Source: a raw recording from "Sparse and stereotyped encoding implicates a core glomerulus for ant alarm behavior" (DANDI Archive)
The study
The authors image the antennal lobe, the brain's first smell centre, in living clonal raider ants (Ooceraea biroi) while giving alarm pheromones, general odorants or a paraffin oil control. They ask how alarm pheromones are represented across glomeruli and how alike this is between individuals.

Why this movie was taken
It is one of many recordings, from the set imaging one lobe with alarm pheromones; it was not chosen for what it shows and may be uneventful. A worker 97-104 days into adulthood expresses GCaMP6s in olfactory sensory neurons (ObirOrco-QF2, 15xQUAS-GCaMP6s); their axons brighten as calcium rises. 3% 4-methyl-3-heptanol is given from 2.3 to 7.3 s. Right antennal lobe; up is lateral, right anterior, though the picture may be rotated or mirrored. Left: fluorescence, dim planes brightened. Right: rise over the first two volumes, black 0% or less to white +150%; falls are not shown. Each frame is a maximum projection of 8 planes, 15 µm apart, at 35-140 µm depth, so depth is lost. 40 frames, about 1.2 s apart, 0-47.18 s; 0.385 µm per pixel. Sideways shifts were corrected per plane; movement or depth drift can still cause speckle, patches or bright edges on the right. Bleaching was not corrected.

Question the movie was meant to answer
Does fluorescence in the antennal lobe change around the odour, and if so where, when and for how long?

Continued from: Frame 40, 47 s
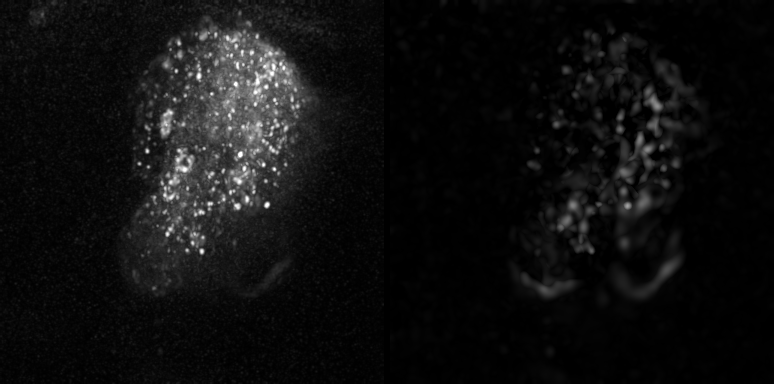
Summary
Olfactory sensory neurons carry odour signals from the antenna to the antennal lobe, where calcium entering their axon terminals drives transmitter release. GCaMP6s reports that input. In insects generally, neurons sharing a receptor converge on one glomerulus, so a response should brighten terminals in place and fade over seconds.

The resting terminals form dense puncta and two small rings. By 2 s one ring has broken into puncta, re-forming at times, so the tissue moves through the imaged planes. No response appears during delivery. Between 8 and 10 s one group of central-anterior terminals, a curved strip about 20 µm long, brightens by roughly 30-40%. Its arm and anterior spot hold that rise through 15 s, then fade unevenly to near their earlier level by about 35-40 s. The core at the strip's medial end flickers with the movement and recurs at 27-29, 33 and 46 s. The anterior-medial edge brightens at 8, 13, 16, 21, 24-28, 41 and 47 s, usually with the lobe's margin or a band outside it, so displacement probably explains it.

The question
Fluorescence probably does change with the odour, at one small site. The central-anterior strip steps up at about 10 s, peaks near 12 s and stays raised for some 25 s. That start fits this kind of recording in this species, where volumes 1-5 serve as baseline and peaks are measured over volumes 9-14 (PMC11265976). Two comparisons favour calcium over movement: the strip is brighter at 10 and 17 s than at 7 s, when nearby puncta lay similarly, and the arm's site also steps up at volume 9, more weakly, in a repeat of the odour in this ant. In another trial from this ant, 6-methyl-5-hepten-2-one raised a different site, about 20 µm more lateral, at about the same time. Sparse activation agrees with earlier work on this pheromone (PMC11265976). I see no broad response. One caution remains: no paraffin oil trial was compared, and movement and the hidden falls could mask weak responses or inhibition.

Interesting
1. The strip stays raised long after the valve closed. Odour could linger at the antenna, or these neurons could keep firing; I cannot tell which. Its core may belong to the same glomerulus, but in the repeat trial it was bright as the valve opened, so my confidence there is low. Faster imaging with a calcium-insensitive red marker, plus a measure of odour at the antenna, would separate these.

2. A V-shaped band beyond the lobe moves partly on its own. Movement is fairly certain, but the first two volumes are the baseline, so its start cannot be tied to the valve; in the repeat trial the band was already visible at 0 s. The ant could be contracting head muscles, or the band could be trachea. Filming the mouthparts and antennae across pheromone and paraffin oil trials, and staining muscle, would test this.

3. Some resting terminals form rings, still partly visible at 47 s, and the responding strip is curved. Sensory axons may occupy mainly a glomerulus's outer region, as described in honeybees (PMC4148592), leaving the core to other neurons. I am moderately unsure, since uneven expression or indicator aggregates could look similar. High-resolution stacks with synaptic and projection-neuron labels would show what fills the centre.

